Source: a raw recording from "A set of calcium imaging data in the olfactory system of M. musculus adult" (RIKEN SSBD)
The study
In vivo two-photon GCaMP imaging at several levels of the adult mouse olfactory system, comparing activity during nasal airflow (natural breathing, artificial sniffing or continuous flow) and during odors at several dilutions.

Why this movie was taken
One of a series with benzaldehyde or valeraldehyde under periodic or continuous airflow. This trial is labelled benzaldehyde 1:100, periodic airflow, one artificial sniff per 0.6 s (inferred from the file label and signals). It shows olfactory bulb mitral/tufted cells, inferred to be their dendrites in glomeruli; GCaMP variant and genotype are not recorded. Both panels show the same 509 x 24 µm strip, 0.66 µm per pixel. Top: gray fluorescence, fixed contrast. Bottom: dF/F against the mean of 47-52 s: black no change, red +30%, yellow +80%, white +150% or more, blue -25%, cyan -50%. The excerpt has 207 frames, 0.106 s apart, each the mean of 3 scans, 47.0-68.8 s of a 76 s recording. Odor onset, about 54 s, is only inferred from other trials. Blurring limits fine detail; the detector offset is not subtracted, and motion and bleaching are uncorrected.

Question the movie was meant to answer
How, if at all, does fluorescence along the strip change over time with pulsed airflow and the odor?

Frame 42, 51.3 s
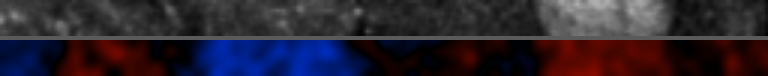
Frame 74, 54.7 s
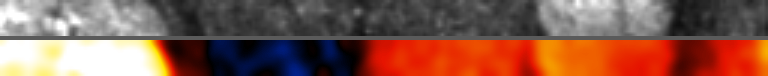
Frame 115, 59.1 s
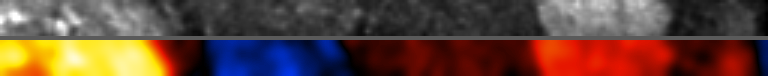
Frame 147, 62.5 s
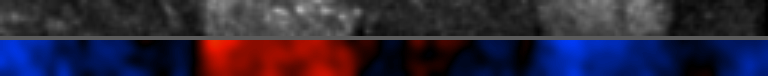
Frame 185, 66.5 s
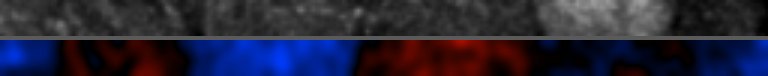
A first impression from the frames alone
Broad territory's airflow response is suppressed at both odor onset and odor offset, with recovery between. Its peaks drop from about 20% to 6-9% when neighbours burst, regain about 20% by 59.4-60.0 s while the near end is still strongly active, and then fail at 60.7 s (peak still below the mean) with a trough of -34% at 61.1 s. The second suppression begins just as the near-end drive collapses, so it cannot simply scale with current neighbour activity. Inference: a transient inhibitory circuit that responds to change, an inhibitory odor effect on the sensory neurons with its own offset, or a disturbance of the air pulse when the odor valve switches. The last would explain why both events coincide with switching.

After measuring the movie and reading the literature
Airflow beat falters when odor starts and stops
In both of two benzaldehyde trials, one patch of a mouse's smell centre that pulses with every puff of air pulsed more weakly when the odor started, recovered while it stayed on, and faltered for about one beat after it stopped, while at least one neighbouring patch kept its full beat.

The cause could not be tested: no blank-valve trial, pressure trace, sensory-axon image or drug test came with these movies. What can be tested is the event.

Several territories in this strip of olfactory bulb, probably glomeruli, brighten with each 0.6 s air pulse before any odor arrives. In the broad territory, benzaldehyde weakened this beat to 0.55 of baseline at onset in trial 131 and 0.52 in trial 130. With odor still on, it recovered to at least 0.91 and 0.85. Just after the odor, it fell to 0.39 and 0.22. In each trial one broad peak of 36 lay below the mean, and it was this one. The failed beat moved from 60.6 to 61.0 s with the later odor of trial 130. So the reader's observation holds in 2 of 2 benzaldehyde trials of one field.

Making the movie did not create it. Averaging three scans per frame changes a simulated constant beat by at most 16%, subtracting bleed from the near end leaves both events, and no frames repeat. Motion stayed within 0.2 px.

Two results narrow the claim. At offset, the bright territory kept its beat in both trials, and the dim one only in 131, so a lost pulse cannot be the sole cause. But near and right weakened too. After valeraldehyde, near, bright and right fell to 0.08-0.26 of baseline in both periodic trials. Weakened airflow beats after odor are therefore common here; the broad territory stands out by recovering between the two events and within 1-2 s of the second. Second, onset is impure: an early extra rise comes first and several territories shift about 70-90 ms earlier, so altered pulse timing may contribute.

I favour, at about 55%, an after-effect of odor, either sensory adaptation or lingering inhibition, masked by weak odor drive until the odor leaves. Against this, the broad territory shows no net brightening under benzaldehyde (-6 and -12%), valeraldehyde silences it throughout, and its later beat exceeds baseline. A lateral circuit that responds to change is possible, but nothing here requires it.

The record holds no paper text, and the probable source, Iwata and colleagues 2017, was not readable. The nearest paper I opened, PMC8059884, shows adapting and suppressive sniff-by-sniff input to mitral/tufted cells. What remains new is the weakening of a plain-air beat at both edges of one odor, seen in one territory and two trials.

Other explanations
1. Weak, missed or altered air pulse at valve switching: about 12%. Against: bright beats normally at offset in 2 of 2, and dim in 1 of 2. For: three territories weaken together at offset (near, broad, right), and several shift about 70-90 ms earlier at onset. It could contribute at onset; a territory-selective sensitivity to a changed pulse is not excluded.
2. Transient lateral inhibition triggered by change: about 20%. For: timing matches the near-end burst and collapse. Against: near stays above 3 times its baseline beat while broad recovers. Near, itself strongly excited by the odor, also weakens afterwards, which a signal from active neighbours does not require.
3. Direct odor inhibition of the sensory neurons with a separate offset effect: about 11%. For: valeraldehyde silences broad throughout. Against: the benzaldehyde beat recovers with odor present.
4. Motion, scatter, averaging, display or excerpting: about 2%. Frames averaging 3 scans change a simulated constant beat only to 0.84-1.08 of its mean. Removing a near-end bleed of 0.05-0.20 leaves onset at 0.34-0.51 and offset at 0.25-0.49; the slope in the gap beside it bounds bleed near 0.05-0.06. The 47-68.8 s excerpt contains both odor edges. Slow focus change was not measured, but neighbours do not change together.

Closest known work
Nearest opened: PMC8059884 (passages), 2 Hz inhalation imaging of glutamate and calcium in mitral/tufted cells. Same: facilitating, adapting and suppressive changes over successive sniffs; suppressed calcium is nearly always accompanied by suppressed glutamate, favouring an input-level cause. Left as new: an odor-free airflow beat weakened at both edges of one odor and recovering between them, in one territory, 2 of 2 trials.
PMC3578271 (passages): juxtaglomerular ON, INHIBITED and OFF responses; OFF are calcium rises at offset, the opposite sign, with no airflow beat.
PMC4585128 (passages): glomerular habituation after 30 s of odor, attributed to sensory-neuron adaptation; lasts minutes and was tested with odor, not air.
PMC7335155 (passages): antagonism in sensory neurons, but for odor mixtures.
PMC13116878 and PMC7378796 (passages): airflow-driven sniff locking, citing Iwata 2017; no offset failure in the passages read.
PMC5179112 and PMC6597857: search abstracts only.

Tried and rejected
Global missed pulse as sole offset cause: rejected on bright (2 of 2) and dim (1 of 2). Sampling by 3-scan averaging: simulated, too small. Near-end scatter: subtracted, both events stay. Duplicate frames: none. Motion and saturation: rejected for 131 and 130. Registration failed for 135 and 134 (spurious jumps on dim strips), so their motion is unmeasured. A fit with a 0.6105 s period gave inconsistent phases and was replaced by 0.600 s. My first draft said that neighbouring patches followed the failed pulse; the new count (2 of 4 in 131, 1 of 4 in 130) made me narrow it.

